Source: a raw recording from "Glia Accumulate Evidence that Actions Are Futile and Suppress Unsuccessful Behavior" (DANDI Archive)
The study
Paralysed larval zebrafish swim fictively in virtual reality. Tail electrodes record swim commands while a forward-drifting grating prompts swimming. In closed loop each swim moves the grating backward; in open loop this feedback is withheld. The study asks how the brain detects that actions are failing and switches between active and passive behaviour.

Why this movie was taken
It is one of many whole-brain light-sheet recordings of neurons, radial astrocytes or both. This one shows neurons only (GCaMP6f, brighter with more calcium) in a 7-day-old larva. View from above, forebrain left, hindbrain right. Left panel: fluorescence. Right panel: change from each pixel's 20th percentile in this clip, black 0 to white +105%. Mean of 4 mid-depth planes, so depth is merged; pixels binned 4x4; no motion or bleaching correction. 150 frames, 0 to 54.59 s, about 0.37 s apart; scale not recorded. Open loop and forward drift throughout. Swimming: one very strong bout at 9.3 s (its end is not given; the next listed no-swim period starts at 14.5 s), then six bouts from 21.3 to 24.5 s; none detected afterwards. The excerpt was placed around a randomly chosen swimming stop, not picked for its content, and may be uneventful.

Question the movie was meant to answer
Does neuronal calcium change during or between swim bouts without visual feedback, and if so where and when?

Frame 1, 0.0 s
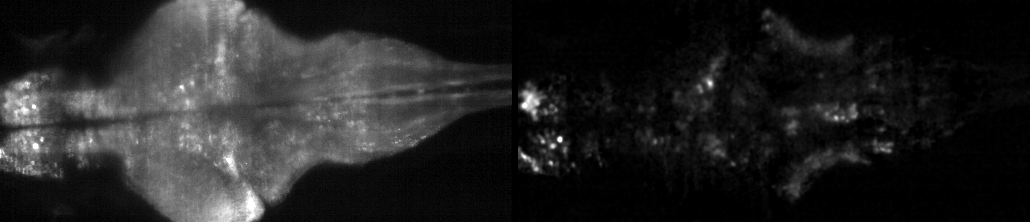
This is the brain of a 7-day-old zebrafish larva, with GCaMP6f reporting calcium in its neurons. In larval zebrafish generally, forward drift is read by the retina and pretectum, and midbrain and hindbrain premotor neurons send swim commands to the spinal cord, while the cerebellum and inferior olive help compare each command with the visual motion it should produce. In open loop that feedback never comes. The study found that noradrenergic hindbrain neurons signal this failure to radial astrocytes, whose calcium rises and drives swim-suppressing GABAergic neurons of the lateral medulla (PMC12265949). Astrocytes are unlabelled here, so only the neuronal side can be followed.

The larva is between detected bouts, with the strong one still 9 s away, yet its brain is not silent. Scattered forebrain neurons and a few midbrain groups sit above their own low baseline. Paired bands along the lateral margins of the rostral hindbrain, probably neuropil, are modestly raised on both sides; position alone does not separate cerebellum, lateral medulla and lateral-line centres there. Farther back, compact clusters are active beside the midline and more laterally, mainly on one side; this lopsidedness might reflect direction- or turn-related hindbrain populations. Most of the hindbrain is near baseline. One frame cannot separate spontaneous activity, visual drive or decay from earlier swimming, and bleaching could inflate early values.

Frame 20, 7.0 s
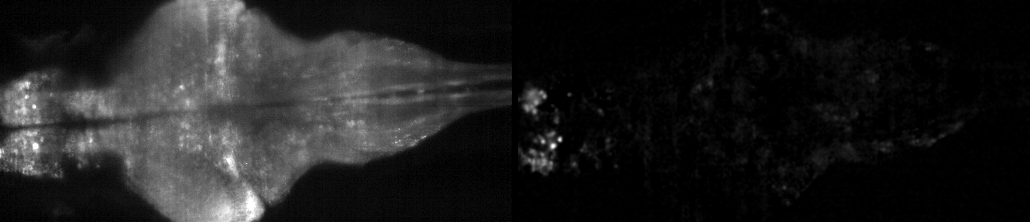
The hindbrain quiets while the forebrain stays active. The clusters near and lateral to the midline sink steadily toward baseline over about six seconds. The paired lateral bands also weaken, but in fits: on both sides together they sag, brighten again at 5.1 to 5.5 s, and dim abruptly at 5.9 s. Drift never changed, so sensory drive alone does not explain the fall. GCaMP6f usually decays faster than the clusters do, so firing was probably tapering, perhaps after swimming before the clip, which these frames cannot confirm. Bleaching could add to the decline, but the patchy, region-specific loss suggests real activity falling, and the bands' matched ups and downs suggest a shared bilateral input.

In the forebrain, a few compact cells stay bright almost throughout, while diffuse patches on both sides fade by about 4 to 5 s. They then rise again by 7.0 s, on one side in a new, more medial group. With no swim detected and drift steady, this is probably spontaneous forebrain activity. It precedes the strong bout by over 2 s, so a link to it is unproven. A faint one-sided glow along the caudal hindbrain margin could be weak activity or slight tissue shift.

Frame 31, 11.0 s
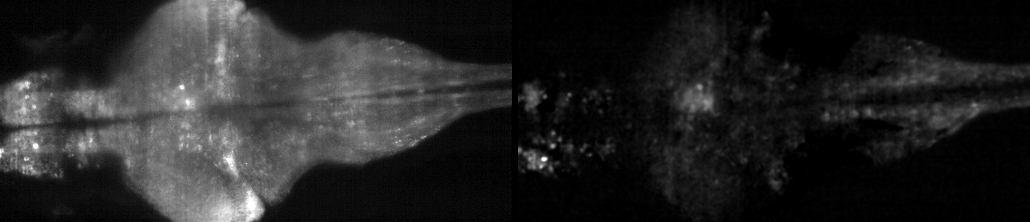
The strong bout at 9.3 s is followed by activation of the brain's motor output end. The caudal hindbrain is near baseline at 8.8 s apart from its one-sided margin, faintly up on both sides by 9.5 s, and still climbing at 11.0 s into the spinal cord. Premotor neurons and descending axons there probably carry the swim command. GCaMP6f rises within a fraction of a second, so the slow climb suggests sustained firing or progressive recruitment, though the bout's end is not stated.

A compact medial midbrain group, mainly on one side, brightens clearly by 10.3 s and stays up, with individual cells standing out. It might include tegmental or nMLF-like premotor neurons. The surrounding midbrain rises weakly on both sides. Forebrain cells stay active without a clear bout-locked rise.

As the command starts, the paired lateral bands of the rostral hindbrain do the opposite: both lose about a tenth of their fluorescence between 8.8 and 9.5 s and stay down. The larva is paralysed and the tissue shows no lateral shift, so a bilateral fall in firing is likelier than movement, although a change in depth cannot be excluded. Other work offers two candidates: swim-suppressing lateral medulla neurons, whose activity falls as swim vigour rises (PMC12889612), or lateral-line input, which fictive swimming silences (PMC6947483).

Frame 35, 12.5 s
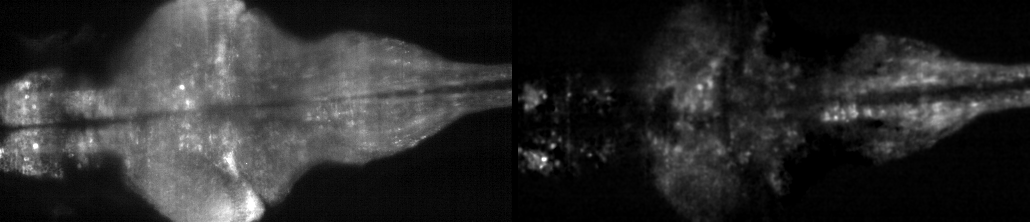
Activity in the caudal hindbrain is still building more than 3 s after the strong bout began. Both sides brighten steadily toward the spinal cord, and on one side a row of compact cells beside the midline, already faint at 11.0 s, strengthens in place. These could be reticulospinal or other premotor neurons, but position alone cannot identify them. A brief volley at 9.3 s should have left GCaMP6f fading by now, so firing probably continues, either because the bout is prolonged or because it left a persistent state. Swimming is next listed as absent only from 14.5 s, which favours one long, struggle-like bout. Whether this includes a response to missing feedback cannot be told here.

The midbrain joins more broadly: its medial group stays active while both lateral sides, probably tectum, rise, one more strongly by 12.5 s. Drift is unchanged, so arousal or motor-related input is plausible. The brightest forebrain cells dim slightly, so this is not a uniform whole-brain rise.

The lateral rostral hindbrain bands stay at their low throughout, the reverse of the motor regions. A dark patch lateral to the row fills in as its own signal climbs from baseline, which suits spreading recruitment; the brain itself does not shift.

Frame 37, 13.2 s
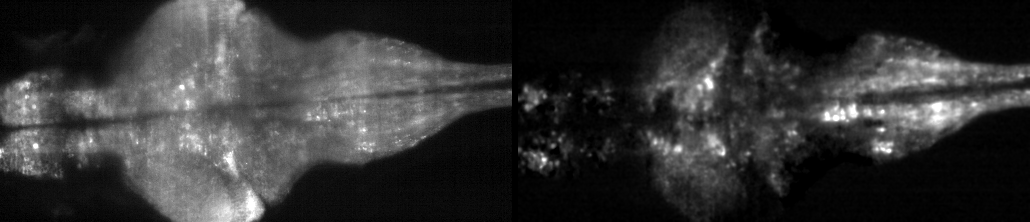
Neuronal firing accelerates sharply almost 4 s after the strong bout started. The row of cells beside the caudal hindbrain midline, already ramping for about two seconds, nearly doubles its signal within 0.7 s, and a compact lateral cluster on the same side, just emerging at 12.5 s, stands out by 12.8 s and is strong by 13.2 s. The neuropil and tracts toward the spinal cord rise on both sides. In the midbrain, the medial group strengthens and matching groups across the midline, slower to start, nearly catch up, while forebrain cells stay level or dim.

Such near-simultaneous, cell-sized rises indicate input shared by midbrain and hindbrain, and tissue movement explains them poorly. Mounting effort or a late burst within the same long bout is the simplest guess, since swimming may last until 14.5 s. The lateral cluster is an unlikely match for the lateral medulla neurons linked to swim suppression: in other fish those are less active as swim vigour rises (PMC12889612), whereas this cluster brightens with the motor output. Position and timing alone cannot settle it.

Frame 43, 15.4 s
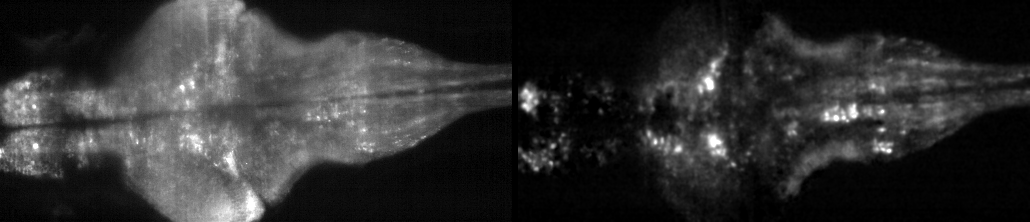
The hindbrain's broad motor-related activation collapses, while selected neurons stay active. The caudal neuropil and tracts peak near 13.6 s, ease slightly until 14.7 s, then dim sharply by 15.4 s. This follows the start of the listed no-swim period at 14.5 s, so descending drive has probably ended and GCaMP6f is decaying.

The medial row and lateral cluster on one side remain bright, and a cell across the midline, lit by 13.9 s, persists more weakly. The medial midbrain groups also hold while the diffuse tectal rise fades. Continued firing is plausible in these cells, perhaps signalling recent effort or helping maintain the pause, but slower decay from stronger activation is an alternative.

The lateral rostral hindbrain bands switch the other way. Held below baseline for more than 5 s, they jump on both sides at 15.0 s, within one frame of the caudal fall, and peak at 15.4 s well above their level before the bout. Such an overshoot suits release from inhibition. It would also suit lateral medulla neurons that high-amplitude futile swims activate in other fish to suppress swimming (PMC12265949). Their identity is unproven, and a shift in depth remains possible.

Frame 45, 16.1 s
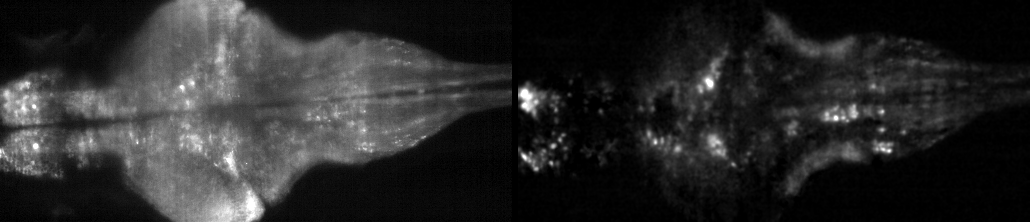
The hindbrain's motor output keeps winding down after the bout. Neuropil and tracts toward the spinal cord dim smoothly on both sides over 0.7 s. With no swim detected since 14.5 s, this fits GCaMP6f decaying after descending drive stopped, and there is no sign of a new command.

The medial row and lateral cluster also fade, but much more slowly, while the weaker cell across the midline falls faster. The diffuse tectal remainder and medial midbrain groups decline too. This uneven, steady loss suits tapering firing plus slow clearance from heavily loaded cells, so it weakens the case for these cells actively holding the pause. The brightest cells sit near the top of the display range, however, so some of their decline may be hidden.

The lateral rostral hindbrain bands stay raised on both sides while the motor regions fall, easing only slightly. A sustained rise that begins as swimming stops is what a pause-related signal would look like, but rebound after inhibition would look the same. One forebrain cluster brightens slightly as the hindbrain quiets, probably independent spontaneous activity.

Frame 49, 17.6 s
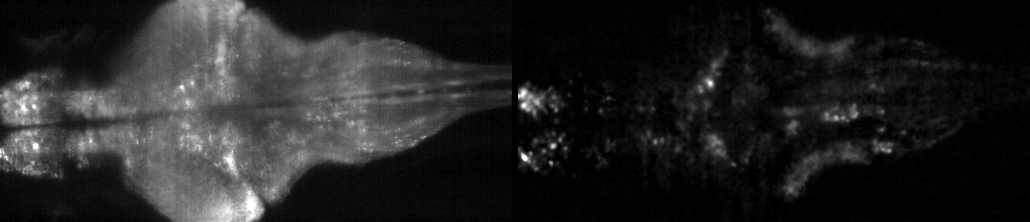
The hindbrain and midbrain neurons recruited by the strong bout keep relaxing, with no new activation in these groups and no swim detected. The medial row, the lateral cluster and the few isolated cells near them dim together and keep nearly the same pattern, as expected if firing has stopped or is tapering and calcium is clearing. Tracts toward the spinal cord approach baseline by 17.6 s, while these cells remain visible about 3 s into the pause. That is slow for GCaMP6f alone, so some weak residual firing is possible.

The lateral rostral hindbrain bands do not share this decay: both persist, and one strengthens slightly up to 17.2 s. They occupy the same margins as the bands seen at 0 s, so sustained activity between bouts is plausible, and their slow fluctuation argues against a fixed offset left by the bout.

The forebrain cluster that brightened by 16.1 s dims again from about 17 s, which fits independent, fluctuating activity.

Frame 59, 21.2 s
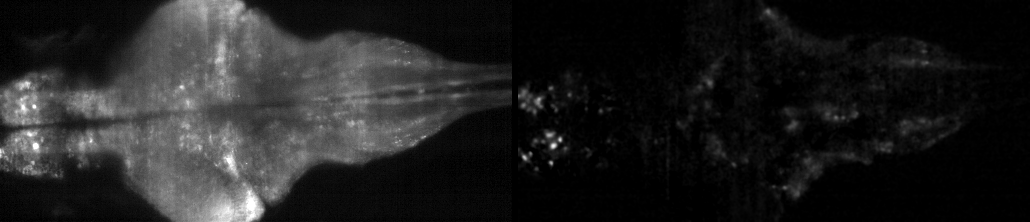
The calcium load left by the strong bout keeps draining from the hindbrain, and a faint new rise appears as swimming resumes. The medial row and lateral cluster dim gradually in place, but stay visible almost 7 s into the pause. Such slow loss suggests some residual firing beyond GCaMP6f decay. A small group just ahead of the row holds better until about 20 s, then fades too, so any separate input it receives is modest. The medial midbrain groups sink close to baseline.

Both lateral rostral hindbrain bands now fade, one mostly by 19.4 s and the other more slowly, reaching roughly their pre-bout level. Their raised state therefore outlasts the strong bout by about 5 s and wanes before swimming returns, the order expected if waning suppression permits it, though one instance cannot show cause.

At 21.2 s the caudal hindbrain margins brighten weakly on both sides, within one frame of the bout listed at 21.3 s, so renewed premotor drive is likely. Forebrain cells on one side brighten from about 19 to 20 s, before this rise, so they probably vary independently.

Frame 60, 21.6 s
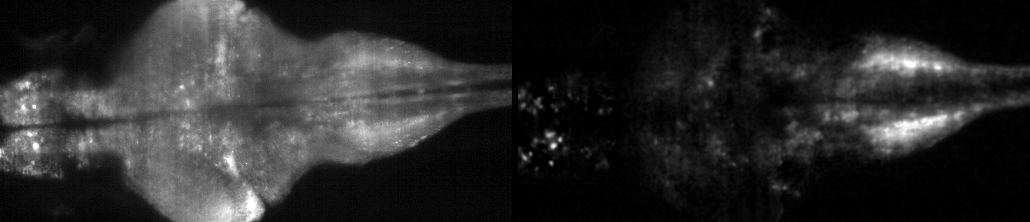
The resumed swim command recruits the caudal hindbrain on both sides almost at once. Two long columns flanking the midline jump from barely raised to near the top of the range in one 0.37 s step, about 0.3 s after the bout listed at 21.3 s. The columns occupy the sites of the faint 21.2 s rise, which was therefore probably real premotor drive starting up. Bright compact spots sit within a diffuse glow, as expected if premotor cell bodies and their neuropil fire together.

This response is far faster than the slow build-up after the strong bout, and lacks its strongly lopsided cell groups. That suits a brief, bilateral forward-swim drive, although the swim's form is not recorded. Midbrain neurons rise only weakly.

The medial row brightens too but loses contrast against the surrounding glow. The lateral rostral hindbrain bands dim at the same moment, more clearly on one side, repeating their opposition to the swim command, and the brain shows no shift that would explain it.

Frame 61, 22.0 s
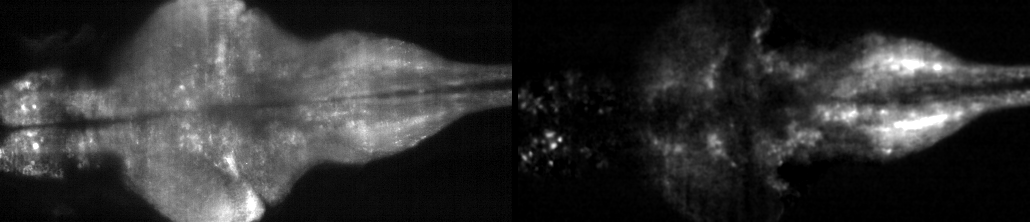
The swim command is still building, and it now engages cells well beyond the caudal columns. In 0.37 s both columns brighten further along their whole length, most strongly toward the spinal cord, and their compact parts reach the top of the display range. Neuropil and cell bodies rise together, as expected if premotor firing continues while calcium accumulates. The 21.3 s bout is listed among the strongest of the clip, so this may be its calcium peak, though a second bout could contribute.

Groups farther forward beside the hindbrain midline brighten too, mainly on one side, as do a small spot at that side's lateral margin and medial midbrain groups on both sides. This suggests shared recruitment of midbrain and hindbrain, with the midbrain lagging the caudal drive. Forebrain cells stay level, so they are not simply following the swim.

The lateral rostral hindbrain bands remain depressed beside brightening neighbours. The boundary is sharp because opposite signals abut there, not because the tissue has moved.

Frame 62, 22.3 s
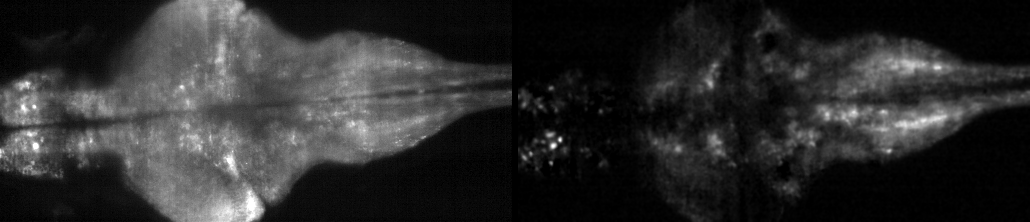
The drive to the caudal hindbrain pauses or ends, and calcium in both columns falls together. Within 0.37 s they lose about a third of their signal, with the surrounding neuropil dimming too. The tracts and columns fell at a similar pace once the strong bout ended, so this is simply how fast GCaMP6f clears there after drive stops. Six bouts fit between 21.3 and 24.5 s, so this is probably a gap between commands rather than the end of swimming.

Discrete cells outlast the glow: one in the caudal part of one column, and the lateral spot and medial cells on the other side. Medial midbrain groups hold nearly level on both sides, so they are not simply copying the caudal output and may carry longer-lasting drive or clear calcium more slowly.

The lateral rostral hindbrain bands rebound at the same moment on both sides, a one-frame mirror of the columns that suits release from swim-linked inhibition. Forebrain cells stay level.

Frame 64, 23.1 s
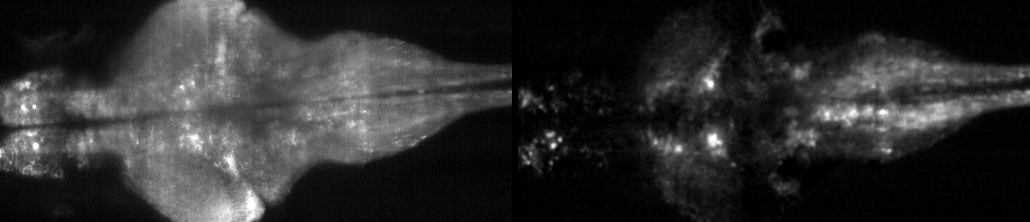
A new swim command begins, and midbrain and medial hindbrain neurons show it first. Compact midbrain groups on both sides brighten step by step over 0.7 s, and their brightest cells approach the top of the display range, while the outer columns stop fading by 22.7 s and then hold, with one side edging up. One of the clip's strongest bouts is listed at 22.9 s, so this frame probably catches its start. The midbrain groups may sum drive across closely spaced bouts, as nMLF or tegmental premotor neurons could, but position alone cannot identify them.

Beside the caudal hindbrain midline, a row of compact cells on one side also strengthens in place, and the neuropil behind it spreads medially toward the spinal cord. The matching territory across the midline stays weaker and diffuse, so the onset is lopsided. A left-right bias or one side leading is plausible, though swim direction is not recorded.

The lateral rostral hindbrain bands darken again on both sides as the command starts, in step with their earlier dips. Forebrain cells do not join the rise.

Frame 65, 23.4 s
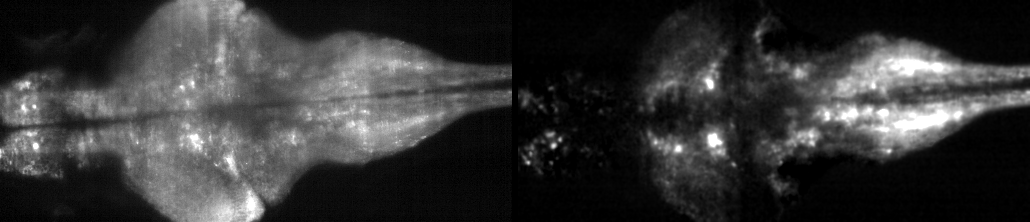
The new swim command now fires both caudal hindbrain columns together, following the strong bout listed at 22.9 s. Within 0.37 s both go from moderate to the top of the display range, in about the same territory as at 21.6 to 22.0 s, so the same premotor cells and neuropil are probably reused from bout to bout. This supports reading the 22.3 s fall as a gap between commands. The lopsidedness at 23.1 s was brief, perhaps one side leading.

The medial row brightens further, and a compact cell across the midline joins it. Medial midbrain groups, already high, climb again, consistent with calcium summing across bouts. Forebrain cells do not follow.

The lateral rostral hindbrain bands stay dark on both sides while the columns fire. They have now dimmed with each clear surge of the caudal columns, which strengthens the case for a population inhibited, directly or indirectly, by the swim command.

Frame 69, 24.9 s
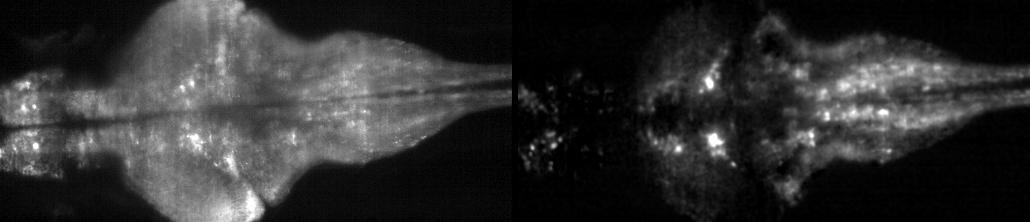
The caudal hindbrain makes its last strong output of the series, then winds down as swimming ends. Both columns brighten a little further and spread to their widest by 23.8 s, drop sharply by 24.2 s, slow their fall at 24.5 s, and fade again by 24.9 s. At 24.5 s the tracts toward the spinal cord rise again, one cell across the midline from the medial row rebrightens, a small cell near the caudal midline appears, and the lateral rostral hindbrain bands dip on both sides. Together these mark a weak final command that recruited little of the columns, matching the end of the listed series at 24.5 s.

As at 22.3 s, the columns and their neuropil lose signal first, while the medial row's brightest cell and the lateral spot outlast them. The medial midbrain groups fall less, which suits longer-lasting drive or accumulated calcium there. The forebrain does not follow.

The lateral bands recover at 24.2 s and again at 24.9 s, each time the swim output falls, and now stand above their level before the series. Whether the stop is actively imposed cannot be told yet.

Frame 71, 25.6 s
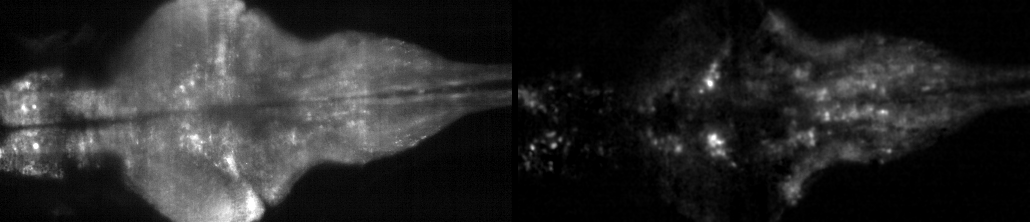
The caudal hindbrain's motor network is running down, with no sign of another swim command. About a second after the last listed bout, both columns and the tracts toward the spinal cord lose roughly half their remaining signal over 0.7 s, in two smooth steps. That pace suits GCaMP6f decaying after drive has stopped.

Compact cells again outlast the neuropil: the medial row's brightest cell, a few cells across the midline and the lateral spot dim in place but still stand out. The medial midbrain groups now shrink and dim on both sides too, so I would favour accumulated calcium clearing slowly there over longer-lasting drive.

The lateral rostral hindbrain bands are the exception: they stay raised on both sides while everything recruited by the swim declines. No other neuronal group switches on as swimming stops. If these bands include the swim-suppressing lateral medulla neurons known from other fish, they would be the candidate stop signal here, but their identity is not shown, and a suppressive signal could also lie outside these planes. The unlabelled astrocytes that could drive it are not visible.

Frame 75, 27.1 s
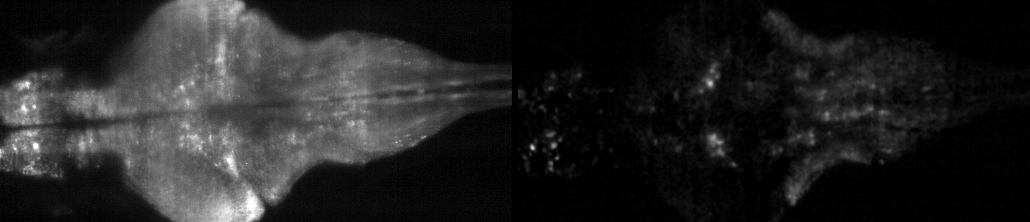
The caudal hindbrain keeps clearing calcium, with no sign of another swim command. Diffuse signal from neuropil and tracts toward the spinal cord fades smoothly to near baseline, while the medial row, a few cells across the midline and the lateral spot dim in place with the same relative pattern. The medial midbrain groups shrink alongside them. This shared, steady loss fits drive that has stopped and slow clearance from heavily loaded cells.

The lateral rostral hindbrain bands behave differently: both strengthen at 26.0 s, one peaking at 26.4 s, then lose about a third of their rise by 27.1 s. A similar raised phase followed the strong bout, so a post-swim rise of a few seconds is a repeated feature. Swim-suppressing lateral medulla neurons, or lateral-line input recovering from swim-linked inhibition, would both fit; the absence of any lateral shift makes relaxing tissue the weaker explanation.

A soft patch in one lateral midbrain side, probably tectal neuropil, appears at 26.4 s and fades over two frames. That suits a brief local burst, probably spontaneous, unrelated to any detected swim.

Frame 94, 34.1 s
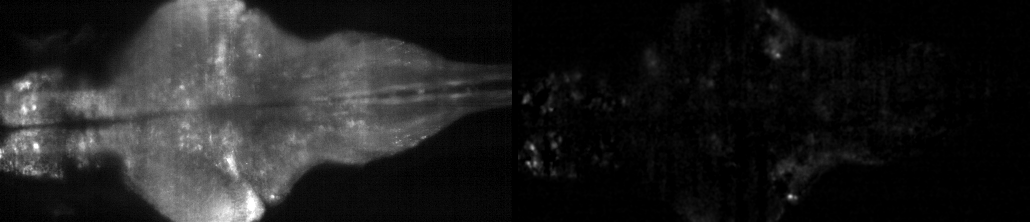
The swim-related network has returned to rest, while a few neurons at the rostral hindbrain margins become active on their own. The caudal columns, medial row and midbrain groups fade without rebounding, most reaching near baseline by about 31 to 33 s. A small pair of cells ahead of and lateral to the row lasts longest, still faint at 34.1 s, which weakly supports separate residual input. Forward drift continues, so it is not driving visible premotor output almost 10 s after the last bout. That fits a passive state, but silence does not reveal whether swimming is being suppressed.

Both lateral rostral bands sag to a low at 29.3 s and return only modestly at 30 s, about 5 s after the last bout. Since the larva stays passive, their strong post-swim phase is shorter than the pause and cannot by itself be maintaining it. A compact spot then grows on one margin, clear by 31.9 s and bright by 34.1 s, when a near-matching spot stands out across the midline. Growth this local suggests firing in single neurons. Forebrain cells dim until 33.0 s, then brighten on both sides, probably spontaneously.

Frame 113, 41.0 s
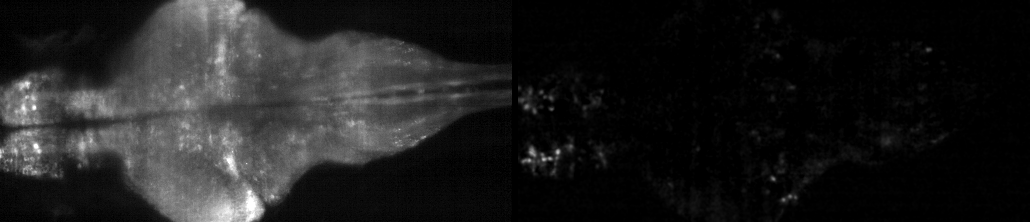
The forebrain produces its own burst while the swim network stays quiet. Its cells dim on both sides until about 36 to 37 s. By 38.8 s a diffuse patch, probably neuropil with a few cell bodies, lights up at the front of one side, while cells and surrounding neuropil brighten across the midline. By 41.0 s the diffuse patch has largely faded, but several compact cells on the other side remain bright. Neither swimming nor drift changes, so this is probably spontaneous telencephalic or olfactory-bulb activity, with shared input a plausible reason for both sides rising together.

The caudal columns and medial midbrain do not reactivate, extending the passive state beyond 16 s. The lateral rostral hindbrain bands stay weakly raised, more on one side, then dip together for a single frame at 40.3 s and partly recover. Such a dip accompanied swim commands earlier, but here no bout is detected. One bright margin spot peaks near 38 s and is still clear after 41 s, while its partner across the midline fades slowly, so these cells vary separately from the bands. Faint specks along the caudal hindbrain margins at 41.0 s lie among bright cells and tissue edges, so a slight tissue shift is as likely as new firing.

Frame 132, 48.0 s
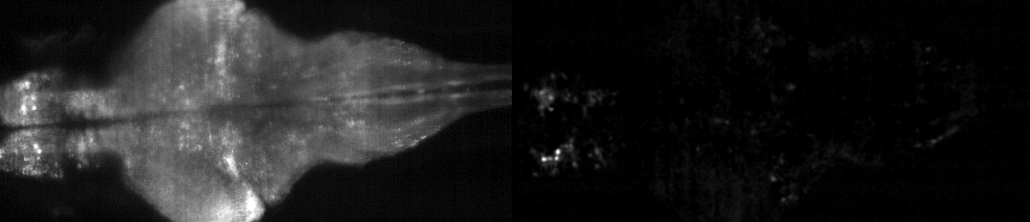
The forebrain keeps firing on its own, but the active cells change while the swim network stays silent. On one side, the frontmost cells fade by 44.7 s; two neighbours behind them then stand out, and by 48.0 s a soft glow, probably neuropil, surrounds them. On the other side, frontal cells dim through 42.9 s and give way to a brief diffuse glow at about 43.2 s, while one cell stays bright throughout and adjacent cells join it from 46.9 s. This piecemeal turnover suits spontaneous activity in small local ensembles rather than one shared forebrain drive.

The caudal columns and medial midbrain groups do not reactivate, so the passive state now exceeds 23 s under constant drift. The lateral rostral hindbrain bands, however, dip together on both sides at 42.5 to 42.9, 44.7 and 47.3 to 47.6 s, recovering within a frame or two, and the tracts toward the spinal cord brighten by a few percent at the same moments. This resembles a miniature of the swim pattern. Weak motor commands below detection, or the spontaneous oscillation described in the lateral medulla of other fish (PMC12889612), could produce it, but a small shared shift in depth is not excluded. The thin streak along one caudal margin persists at the tissue edge, favouring slow drift over firing.

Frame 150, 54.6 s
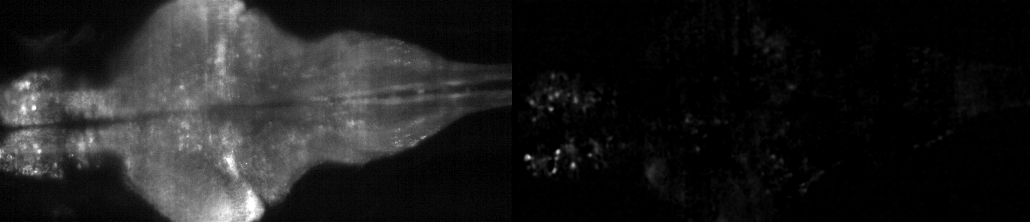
The caudal columns and medial midbrain stay silent to the end of the clip, 30 s after the last detected bout and still under constant drift, while the forebrain keeps changing which cells are active. On one side, the frontmost cells fade by about 51 s, one neighbour stays bright throughout, and cells farther back join at 52.4 and 53.5 s, followed by a new frontal cell at 54.6 s. Across the midline, the soft glow fades as compact cells persist and others join. This again suits spontaneous activity in local ensembles.

The lateral rostral hindbrain bands keep dipping together, at 49.1, 50.9, 52.4 to 52.8 and 54.6 s, and glow again between dips at 50.2, 51.3 and 53.5 s. Each clear dip coincides with a rise of a few percent in the tracts toward the spinal cord. Faint, undetected motor attempts or an intrinsic rhythm are plausible, and a small shift in depth remains possible. A soft lateral midbrain patch at 54.6 s may be a tectal neuropil burst, but the clip ends there.

Overall, caudal hindbrain and medial midbrain calcium rises with swimming and drains afterwards, while the lateral bands fall with swimming and rebound after it. The bands are a candidate for swim-suppressed or swim-suppressing neurons, but nothing here shows which cells impose the pause.

